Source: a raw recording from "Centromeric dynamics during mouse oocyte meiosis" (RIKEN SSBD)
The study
Confocal time-lapses of mouse oocytes in meiosis, on SUMO, PIAS ligases, Sgo2 and PP2A at centromeres, and on centromeric cohesion.

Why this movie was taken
It is one of a set of oocytes expressing a two-colour fusion at kinetochores, with either a cleavable (Rec8f) or a non-cleavable (Rec8f(nc)) Rec8 fragment, going by the names. This oocyte has the cleavable form, mEGFP-Rec8f-mCherry-CENP-C. From the order of the parts, mCherry is on the CENP-C side and mEGFP beyond the Rec8 fragment, so a cut in the fragment could part mEGFP from CENP-C. Left: fluorescence, mEGFP green and mCherry magenta (probable assignment; the archive's colour key seems copied from another set), overlap white; maximum projection of 5 planes 3.9 µm apart. Right: transmitted light, middle plane only. Field 35 µm, 0.138 µm per pixel; 270 frames about 2.01 min apart, 0 to 539.9 min. The meiotic stage at the start is not recorded. Whole-field jumps are probably microscope re-centring. Images are smoothed, gamma 0.8, with fixed contrast per channel; bleaching is uncorrected. Depth is lost in the projection.

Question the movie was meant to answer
Do the green and magenta signals at kinetochores change relative to each other during meiosis, and if so, when and where?

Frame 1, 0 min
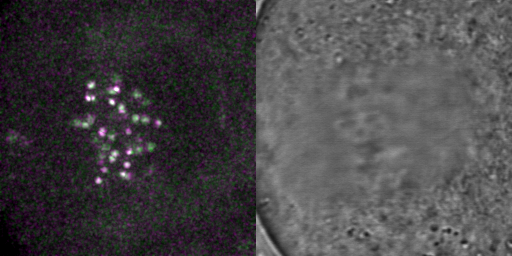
This mouse oocyte appears to be in meiosis I, probably late prometaphase or metaphase, with its chromosomes on a spindle and its centromeric cohesion presumably intact. About three dozen kinetochore spots form a broad group roughly 12 by 15 µm across. In transmitted light, chromosome-like structures lie within a granule-poor zone, probably the spindle, which excludes organelles and extends toward the nearby cortex. The spread on both sides of the chromosome mass fits bivalents, whose homologous kinetochores are pulled toward opposite poles, but the spots cannot be paired reliably in projection.

In meiosis I generally, separase activated by the APC/C cleaves Rec8 along chromosome arms, so homologues part. Sgo2 and PP2A keep centromeric Rec8 dephosphorylated and resistant, holding sister chromatids together until meiosis II. The fusion places a Rec8 fragment at kinetochores via CENP-C, as a probable separase sensor: cutting should release mEGFP while mCherry stays.

Both fluorophores now coincide at most kinetochores, so the sensor appears largely uncut. Their balance varies between spots, which may reflect depth or channel registration as much as biology. A faint two-colour patch lies apart, toward the cortex; its identity is unclear. The test is whether mEGFP drops relative to mCherry at anaphase.

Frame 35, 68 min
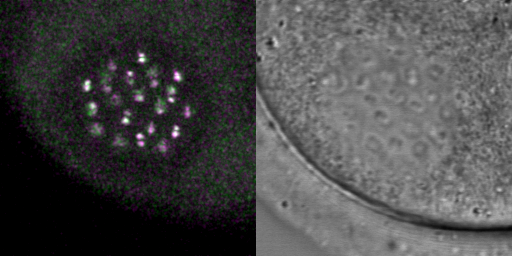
The chromosomes stay together as one group, probably aligned in metaphase I, while the spindle appears to turn from roughly side-on to nearly pole-on. The kinetochores progressively spread into a rounded field and, by 46-68 min, gather into about 20 clusters, many of them close pairs. In transmitted light, small separate ring- or dot-like chromosomes now sit in a round, granule-poor zone, as a spindle cross-section would look.

Mouse oocytes carry 20 bivalents, so each cluster is probably one bivalent whose homologous kinetochores nearly overlap along the viewing axis. The closer spacing would then be foreshortening, not lost tension, although some doublets could be sister kinetochores. The pairing that was unreliable at the start is now largely readable and supports meiosis I. The frames cannot tell whether the spindle turned or the whole oocyte rolled.

mEGFP and mCherry still coincide at most kinetochores without a consistent shift toward mCherry, so separase has probably not yet cut the sensor.

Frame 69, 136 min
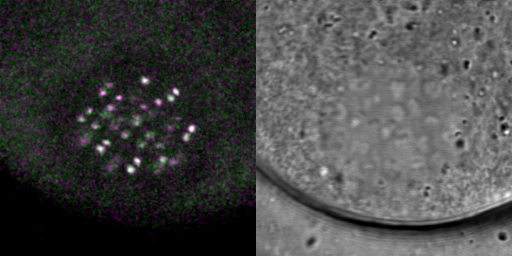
The oocyte stays arrested before anaphase: its chromosomes remain a single group in the granule-poor spindle zone, and neither kinetochore set moves off toward a pole. The clearest pairs have nearly parallel axes at each moment, and these axes swing together, most obviously between 124 and 136 min. Such common turning suggests that the whole spindle, or the oocyte, is rotating slightly.

Shared alignment is what opposing spindle pull on bivalents would produce, and it weakens the earlier idea that these doublets are co-oriented sisters in meiosis I. Bi-oriented sisters in meiosis II could look similar, so the stage still rests on what follows. Clear pairs widen modestly, from roughly 0.9 to 1.3 µm, probably because the spindle tilts away from pole-on; rising tension is also possible, as projection hides depth.

mEGFP and mCherry still coincide at most kinetochores. Their balance varies from spot to spot, without a group-wide loss of mEGFP, so the sensor shows no sign of separase cleavage yet.

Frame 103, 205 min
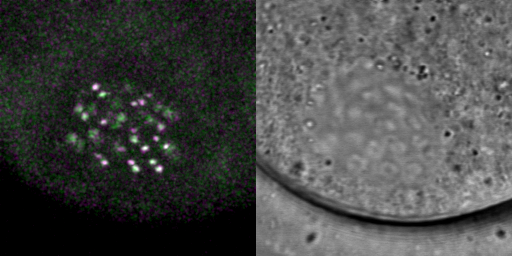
The oocyte remains in metaphase, with its kinetochores in one group of about 20 pairs or clusters and neither set leaving for a pole. The clearest pairs share an axis that swings by roughly 75° overall. It turns quickly by 149 min, stays nearly perpendicular to the nearby cortex until about 171 min, then leans the other way.

Because the spindle is seen almost pole-on, a small wobble in its tilt could produce this large swing, so a true quarter-turn is not required. The shared pair spacing fluctuates between about 1.2 and 1.8 µm, slightly wider on average than at 136 min. A little more tilt would explain that, and nothing suggests that separation is beginning. Several chromosomes look ring-shaped in transmitted light at 205 min, which would suit chiasma-linked bivalents but does not prove meiosis I.

Individual kinetochores lean toward mEGFP or mCherry, and blurred ones often toward mEGFP, probably from focus or channel offset. With no group-wide mEGFP loss, separase has probably not yet cut the sensor.

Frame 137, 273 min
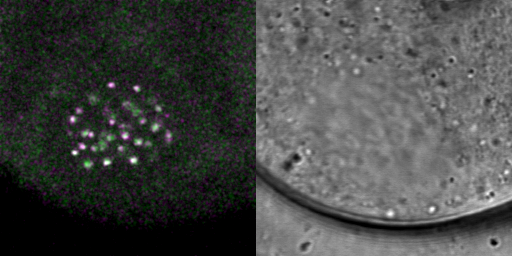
The oocyte remains in metaphase while its spindle probably tilts further from pole-on, so homologous kinetochores move apart in projection and become harder to pair by eye. Across the group they still share one offset. It widens from about 1.6 µm at 205-210 min to about 2.4 µm from 240 min, while its axis keeps nearly the lean it had at 205 min. The few closer doublets that lean otherwise at 273 min are therefore probably chance neighbours.

A shared widening could also be early separation along the spindle, but it levels off after 240 min and the group stays about 14 by 12 µm, so tilt is likelier. The ring-like chromosomes lose definition in the transmitted-light plane after 217 min, while the granule-poor spindle zone persists, so the chromosomes have probably shifted out of focus. From about 240 min a faint patch carrying both markers recurs about 10 µm from the group's centre, roughly along the shared pair axis. It may be an unaligned chromosome near a spindle pole, or an aggregate there, and resembles the outlying patch seen at 0 min.

mEGFP still accompanies mCherry at the roughly 30-38 resolved kinetochores. Many lean toward mCherry at 217 min and toward mEGFP at 251 min, but neither lean lasts, so separase cleavage remains unsupported.

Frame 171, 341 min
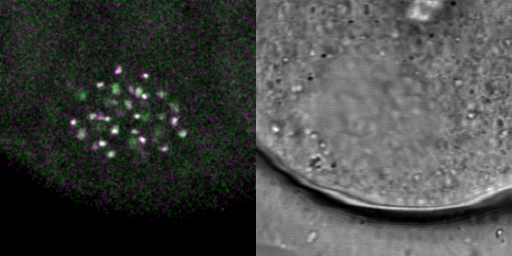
The oocyte still holds its chromosomes in one metaphase-like group. About 30-35 kinetochores keep rearranging in the granule-poor spindle zone, but no set leaves for a pole. The group measures about 16 by 11 µm, slightly longer than before, which suits a plate seen obliquely.

Homologous kinetochores keep a shared offset of about 2.4-2.8 µm until roughly 310 min, then about 2 µm at 320-340 min, with little change of axis. Anaphase would widen this offset and leave compact, departing sets within tens of minutes, so its persistence argues against hidden separation and for a tilted, intact metaphase spindle. The faint two-colour patch recurs about 10-11 µm from the group's centre, close to the same axis. A chromosome stranded near a pole would fit that position, and it could help keep the spindle checkpoint active. An aggregate at the pole is also possible.

Delayed anaphase I and stable metaphase II arrest both fit such a long hold, but metaphase II groups in sister oocytes of this set span only about 10 by 7 µm, so metaphase I is likelier. Securin and cyclin B would be expected to keep separase inhibited. mEGFP still accompanies mCherry, without a lasting group-wide mEGFP loss, consistent with a largely uncut sensor.

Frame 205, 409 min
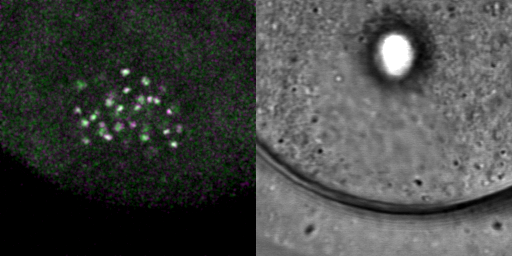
The oocyte still holds metaphase: its chromosomes stay in one group within the spindle zone, and no kinetochore set leaves for a pole. About 30 kinetochores are resolved at 409 min, and the group measures roughly 14-15 by 10-11 µm. Where a shared offset between homologous kinetochores can be read, it remains about 1.7-2.4 µm along nearly the same axis, so the spindle is still tilted and intact. Small, separate chromosome-like bodies sharpen across the granule-poor zone at 363 min, then fade, which suggests that chromosomes drift through focus rather than decondense.

Meanwhile, a large refractile inclusion moves about 6-7 µm toward the cortex over 68 min and comes to border the spindle zone in projection. It is probably an oil droplet left by microinjection, carried by cytoplasmic flow or slight oocyte rolling. The chromosomes do not clearly shift with it, and its depth is unknown.

mEGFP still accompanies mCherry; blurred kinetochores leaning toward mEGFP and others toward mCherry show no lasting group-wide change. Nearly seven hours in, separase has probably not cut the sensor.

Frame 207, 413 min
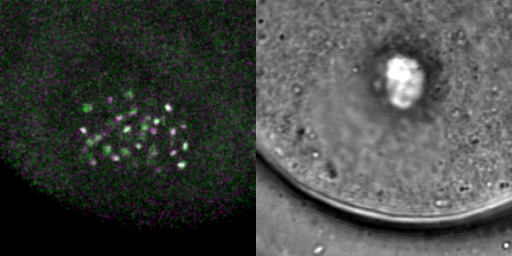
The oocyte still holds metaphase over these four minutes. The kinetochores largely keep their neighbours in a group about 14 by 10 µm, and neither set departs for a pole. The kinetochores, cortex and large inclusion shift together by roughly 3 µm, so this is mainly a stage or focus correction, or slight oocyte rolling, rather than spindle migration.

Some individual kinetochores change balance as focus changes. The one at the group's edge nearest the inclusion was bright in both markers at 409 min, then dims and leans toward mEGFP within about two minutes, while a faint one on the flank brightens in both. Separase cleavage should lower mEGFP relative to mCherry, so this supports the earlier suspicion that such leans come from depth. The sensor still appears largely uncut.

The inclusion now shows a lumpy interior and a small neighbouring body, so a simple oil droplet is less certain; a cluster of droplets or an aggregate is also possible.

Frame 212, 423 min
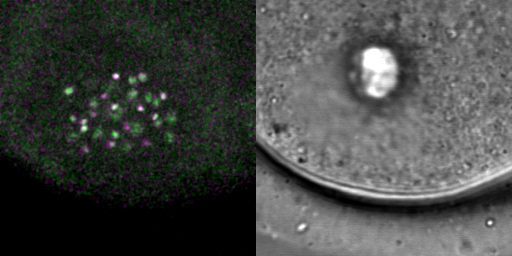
The oocyte still holds metaphase over these ten minutes: its 30 or so resolved kinetochores stay in one group about 14-15 by 10-11 µm, and no set compacts or leaves for a pole. They rearrange enough between frames that most partners cannot be followed. This probably combines small chromosome oscillations or spindle tilt with changing focus. The cortex and inclusion also move between frames, and the cortex outline broadens at 423 min, so part of the final reshuffle comes from a focus change or slight rolling.

mEGFP and mCherry are closely balanced at many kinetochores at 415-421 min. By 423 min, many blurred kinetochores lean toward mEGFP while a few sharper ones lean toward mCherry. Separase cleavage should instead lower mEGFP across the group, so this mixed change gives no sign of sensor cutting.

The inclusion lies about 1-2 µm nearer the cortex at the end, continuing its earlier approach, but unevenly, so real drift is uncertain.

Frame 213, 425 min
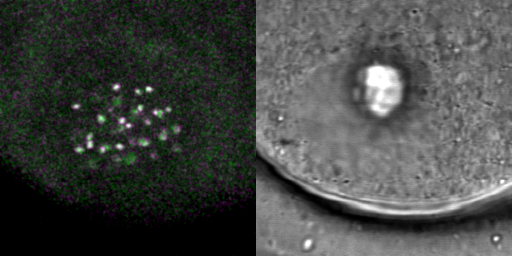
The oocyte still holds metaphase, with about 30 resolved kinetochores in one group of roughly 14 by 11 µm and no set leaving for a pole. Most recognisable kinetochores keep their neighbours, but the group, inclusion, cortex and debris outside the oocyte all shift together by roughly 2-2.5 µm. Because the external debris moves too, this is mainly stage re-centring rather than oocyte rolling or spindle migration.

Many kinetochores now sharpen and show mEGFP and mCherry closely balanced, so the mixed leans at 423 min have largely gone within two minutes. The outlying kinetochore that leaned toward mEGFP is now balanced, and one that leaned toward mCherry probably is too. Sensor cleavage would not be undone so quickly, so changing focus or channel offset is the likelier cause of those leans. With no group-wide mEGFP loss, separase has probably not cut the sensor, consistent with continued inhibition.

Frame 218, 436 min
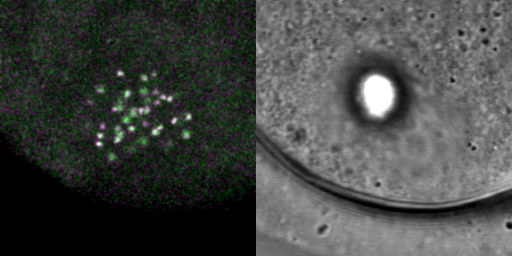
The oocyte still holds metaphase. Its roughly 30-35 resolved kinetochores stay in one group about 13-15 by 10-12 µm, and neither set leaves for a pole. They reshuffle too much between frames for most partners to be followed, probably through spindle tilt and changing focus. At 436 min, faint ring-like outlines, possibly chromosomes, reappear in the granule-poor zone beside the inclusion, as expected if chromosomes drift through the focal plane while staying condensed.

The inclusion, which already overlaps the edge of the kinetochore group in projection, moves about 3.5 µm relative to debris outside the oocyte, while the kinetochores move by less than 1 µm. Its centre comes about 3 µm closer to theirs. Stage re-centring cannot explain this; cytoplasmic flow or slight rolling, with the inclusion at another depth, could. The inclusion looks lumpy at 425 and 434 min but smooth at 428 and 436 min as focus changes, so its texture is not evidence of remodelling.

Several kinetochores lean toward mCherry at 430-434 min, but many lean toward mEGFP or are balanced by 436 min. Such a reversible shift does not support separase cleavage, and the sensor still appears largely uncut.

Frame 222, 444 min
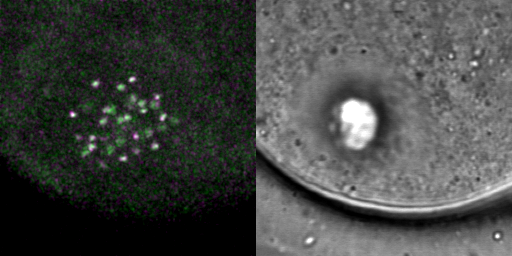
The oocyte still holds metaphase. About 30 resolved kinetochores stay in one group of roughly 14 by 11-12 µm, and no set compacts or leaves for a pole. Faint ring-like outlines, possibly chromosomes, fade by 440 min as debris and cortex reverse contrast, so a focus change explains their loss better than a change in chromosome structure.

The inclusion keeps moving toward the cortex, by about 2.5 µm relative to debris outside the oocyte, and steadily. The kinetochores barely move by the same measure, so cytoplasmic flow or slight rolling with the inclusion at another depth is likelier than spindle migration. It now overlies the group in projection, yet kinetochores show across its outline without being pushed aside, so it probably lies above or below them.

A recognisable outlying kinetochore shifts only slightly in mEGFP-mCherry balance from 440 to 444 min. Elsewhere leans are mixed, with no group-wide mEGFP loss, so the sensor still appears largely uncut.

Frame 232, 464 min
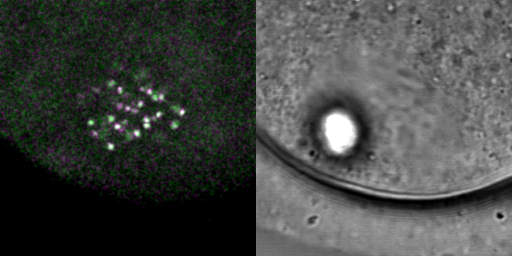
The oocyte still holds metaphase, and its spindle is probably turning away from pole-on. The granule-poor zone now stretches to about 28 µm, compared with about 20 µm around 100-200 min, with the kinetochores midway along it, as expected if the spindle comes to lie more side-on. Faint streaks, perhaps spindle fibres, and chromosome-like outlines also appear there from about 458 min. The 25-34 resolved kinetochores stay in one group without splitting into two sets. The group seems to narrow across its short side to about 10 µm, but this barely exceeds earlier variation.

The inclusion slides off the kinetochore group to its flank, by about 4.5 µm relative to the kinetochores, and closes on the cortex by a similar distance. The kinetochores do not follow, which supports a separate depth and passive carriage by cytoplasmic flow or rolling.

At 454 min sharp central kinetochores lean toward mCherry while blurred outer ones lean toward mEGFP. By 464 min many are bright and balanced, so depth is the likelier cause and the sensor still appears largely uncut.

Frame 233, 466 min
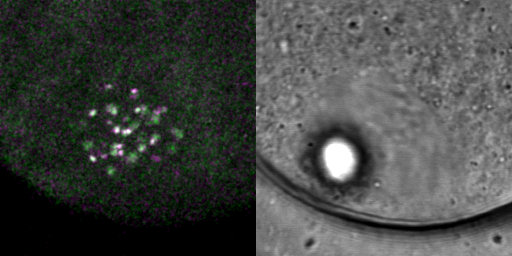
The oocyte still holds metaphase: about 25-30 kinetochores stay in one group, and no set leaves for a pole. The recognisable kinetochores, inclusion, cortex and external debris all shift together by roughly 3-4 µm, so this is mainly re-centring, with a focus change, rather than spindle migration.

The kinetochore group is again about 11-12 µm across its short side. Faint kinetochores on the side away from the cortex are now bright, while several near the cortex blur and dim. The narrowing at 464 min was therefore probably partly kinetochores lost from focus. The granule-poor zone nevertheless stays long, with the kinetochores midway along it, so a spindle lying oblique or nearly side-on remains the better reading. Chromosome-like outlines fade in the zone, leaving faint elongated streaks that may be spindle fibres.

Several kinetochores that were bright and nearly balanced now blur and lean toward mEGFP, while others lean toward mCherry. Separase cleavage should lower mEGFP relative to mCherry across the group, so this mixture again points to depth and a largely uncut sensor.

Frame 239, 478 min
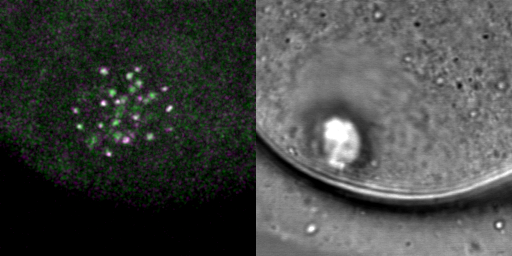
The oocyte still holds metaphase: roughly 25-30 kinetochores stay in one group of about 13 by 12 µm, and no set compacts or leaves for a pole. Their pattern changes abruptly by 472 min, and parts of the new one appear recognisable again at 478 min. With image planes 3.9 µm apart, a small focus change or further spindle tilt could bring a different subset of kinetochores into view, so this reshuffling need not mean chromosome exchange or loss of attachment. The granule-poor zone remains a long oval of nearly 30 µm, so the spindle is probably oblique or nearly side-on rather than pole-on.

A pair at the group's inner edge, away from the cortex, is bright in both markers at 472 min, blurs toward mEGFP at 474 min, and is sharp again by 478 min. Such a reversible lean, opposite to the expected mEGFP loss, again suggests depth rather than separase cleavage.

The inclusion now shifts by less than 1 µm relative to external debris, so its approach to the cortex has paused. Its lumpy interior returns at 474 min, as debris reverses contrast, and so does not show remodelling.

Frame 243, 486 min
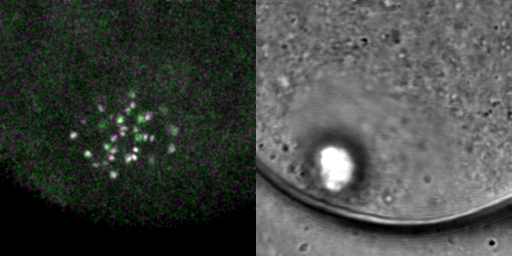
The oocyte still holds metaphase: about 30 kinetochores remain in one group of roughly 14 by 11 µm, and neither set leaves for a pole. By 484-486 min most lie in a denser core with several outliers around it. The overall span is unchanged, so this probably reflects spindle tilt or a different focal sampling rather than chromosomes compacting for anaphase.

Their pattern largely persists to 480 min and then reshuffles by 482 min, just as external debris reverses contrast and the field shifts. A focus change is therefore the likely main cause. Kinetochores, inclusion and cortex also move together by about 1 µm relative to the debris, which suggests slight movement of the whole oocyte; the inclusion gains little, if anything, on the cortex.

Two neighbouring outer kinetochores on the inclusion side blur and lean toward mEGFP at 484 min, then appear sharp and nearly balanced at 486 min. Elsewhere, leans stay mixed. With no lasting group-wide mEGFP loss, separase cleavage of the sensor remains unsupported.

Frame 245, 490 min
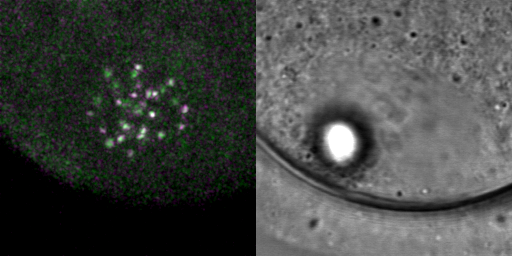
The oocyte still holds metaphase: about 30 kinetochores remain in one group of roughly 13 by 12 µm, and neither set leaves for a pole. The group, inclusion and external debris shift together by nearly 4 µm after 488 min, so this is mainly re-centring. Relative to the debris, the kinetochores and inclusion each move by less than about 1 µm.

Faint ring-like outlines, probably condensed chromosomes, return by 490 min within the area occupied by the kinetochores, again suggesting that chromosomes stay condensed as they drift through focus. Short parallel streaks crossing the spindle zone at 488 min are not good evidence of spindle fibres, because nearby granules look smeared or doubled too, probably from motion during the scan.

Several outer kinetochores lean toward mCherry at 488 min, but by 490 min many sharp kinetochores are balanced and blurred ones lean toward mEGFP. Cleavage of the sensor by separase should produce a lasting mEGFP loss, so it remains unsupported.

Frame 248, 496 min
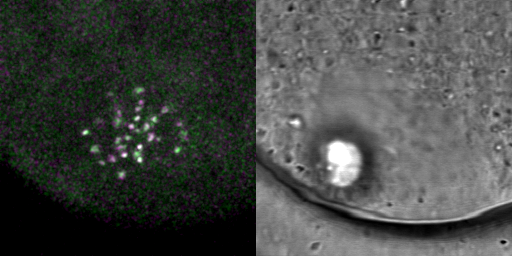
The oocyte still holds metaphase: about 30 kinetochores remain in one group of roughly 13-14 by 12 µm, and neither set leaves for a pole. The kinetochores, inclusion and external debris jump back and forth together by about 2-3 µm, so this is mainly re-centring. Relative to the debris, the inclusion gains no ground on the cortex.

Several outlying kinetochores seem to hold their places from 492 to 496 min while inner ones reshuffle, so the spindle probably stays fairly steady. The chromosome-like rings fade after 490 min as the cortex outline and inclusion texture change with focus. A short streak in the spindle zone beside the inclusion persists from 492 min. Unlike the 488 min streaks, it is unlikely to be scan motion and may be a chromosome edge or spindle fibres.

The kinetochore nearest the cortex, probably the same one throughout, leans toward mCherry at 490 min, toward mEGFP at 492-494 min, and is nearly balanced by 496 min. This reversal, with no group-wide mEGFP loss, again argues against separase cleavage.

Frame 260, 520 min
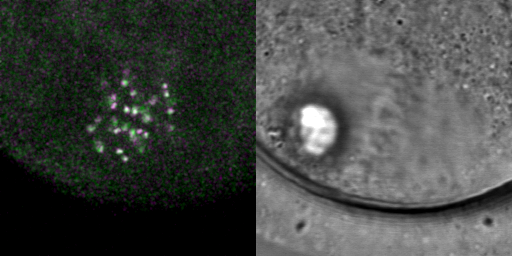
The oocyte still holds metaphase: about 25-30 kinetochores remain in one group, roughly 11-14 by 9-12 µm, and neither set leaves for a pole. Their pattern reshuffles over most four-minute steps, so few can be followed. The group narrows slightly by 516-520 min, within earlier variation.

Faint ring-like outlines and streaks, probably condensed chromosomes with perhaps some spindle fibres, sharpen from 512 min where the kinetochores lie. By 520 min they form a loose band across the middle of the granule-poor zone, which is now about 30 µm long and half as wide, with smooth areas on either side. This is how a metaphase plate on an oblique or nearly side-on spindle would look, so the spindle has probably turned well away from pole-on. The kinetochores do not line up in a thin plate, as expected if the view is still somewhat oblique.

The inclusion resumes moving after about 504 min, by some 2 µm relative to external debris. It now slides mainly along the cortex and away from the kinetochores, which do not follow, again suggesting passive carriage.

Many kinetochores lean toward mEGFP at 508-512 min, but by 520 min many are balanced and some lean toward mCherry. Without lasting mEGFP loss, separase cleavage remains unsupported.

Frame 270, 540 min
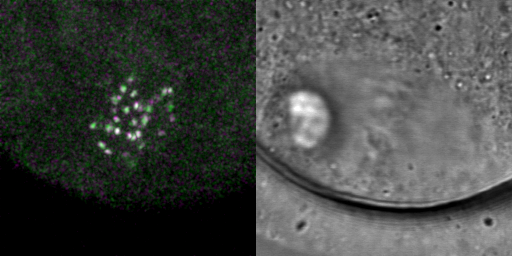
The oocyte ends the movie still in metaphase. About 25-30 kinetochores remain in one group of roughly 11-12 by 10-12 µm, and no set compacts or leaves for a pole. Inner kinetochores reshuffle, but a close pair on the flank away from the inclusion and a few outer kinetochores near it seem to recur.

Chromosome-like rings persist in a loose band from 520 to 540 min, despite focus changes. The band crosses the middle of a granule-poor zone about 30 µm long, so the spindle probably lies oblique or nearly side-on, and a tilted plate would spread its kinetochores widely in projection. The inclusion slides about 3 µm farther along the cortex, and the kinetochores do not follow.

Most sharp kinetochores carry both mEGFP and mCherry, and leans stay mixed. Without anaphase, the intact sensor suggests separase stayed inactive, not that the Rec8 fragment resists it. Nine hours without anaphase would fit metaphase II arrest or a blocked meiosis I. The broad group favours meiosis I, because sister oocytes of this set show smaller, dimmer groups after their first anaphase.

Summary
In meiosis, opposing spindle pull is resisted by Rec8 cohesin until APC/C-activated separase cuts it. The fusion should report that cut at kinetochores by losing mEGFP while keeping mCherry.

This oocyte shows no anaphase. At 0 min its chromosomes lie midway along a granule-poor, probably side-on spindle. By 46-68 min the spindle appears near pole-on, and the kinetochores resolve into about 20 clusters, many of them pairs. Their shared axis swings at 124-205 min, as expected if a whole spindle wobbles. From about 215 min the shared pair offset widens from about 1.6 to 2.4 µm and stays readable until about 410 min, so the spindle tilts while the bivalents hold. From about 440-460 min the granule-poor zone lengthens from about 20-24 to nearly 30 µm, and a chromosome band crosses its middle at 520-540 min. The spindle has then probably turned back toward side-on. An inclusion enters the field by about 295 min and drifts past the group without carrying the kinetochores along.

The stage is most likely a blocked or delayed metaphase I. The group stays about 14 by 12 µm with some 30 bright kinetochores. Two sister oocytes look like this before their first anaphase, and afterwards settle into groups of only about 8-10 by 6-7 µm.

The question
Here the answer is no lasting change. The summed mEGFP:mCherry ratio at kinetochores drifts from about 0.92 in the first hour to 1.06 in the last, mainly because mCherry fades more. Individual leans reverse within minutes, as at 423-425 and 472-478 min. Blurred kinetochores lean toward mEGFP and sharp ones toward mCherry in nearly every frame, so these leans are optical.

Two sister oocytes with the same cleavable fusion show what a cut looks like. As their kinetochores separate, near 160 min in one and 16-24 min in the other, the ratio falls from about 1.05 to 0.5 within roughly 10 minutes. It returns to about 0.9 some 50-60 minutes later, by 77-215 min, presumably because uncut fusion reloads once separase is inhibited again. An oocyte with the non-cleavable form shows no such fall as its chromosomes compact in the first hour. Loss and recovery of sensor colour at anaphase I match other separase sensors in mouse oocytes for the loss (PMC12436617); the recovery is read only from these sister movies. A halving of this kind would have been obvious here. This oocyte is therefore a metaphase baseline in which separase probably stayed off, and it does not itself test whether the fragment can be cut. A small mEGFP loss hidden by bleaching cannot be excluded.

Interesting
1. The spindle turns from side-on to near pole-on by 68 min, tilts from about 215 min, and is probably nearly side-on again from about 460 min. This could be weak cortical anchoring or whole-oocyte rolling. I am confident of the first turn and moderately confident of the second. Labelled tubulin and cortical landmarks, imaged in finer z-steps with and without actin inhibition, would separate these.

2. A faint two-colour patch lies about 14 µm from the group along the spindle zone at 0-14 min, and a similar patch recurs about 10 µm away, roughly along the shared kinetochore axis, from about 240 to 400 min. It could be an unaligned chromosome near a pole. In halved mouse oocytes a single bivalent keeps the checkpoint active (PMC3220673), although other work reports that rare misaligned bivalents do not affect the first division (PMC3898714), so its role in this arrest is a guess. A pole-associated aggregate is the main alternative. DNA staining with Mad2 imaging and deeper stacks would distinguish them.

3. The inclusion, probably an injection oil droplet, moves toward the cortex and then along it, by 2-5 µm per 20 minutes relative to debris outside the oocyte, while the kinetochores stay behind. Cytoplasmic flow or slight rolling could carry it at another depth. Lipid dye and tracking of surrounding granules in 3D, with actin perturbed, would test this.

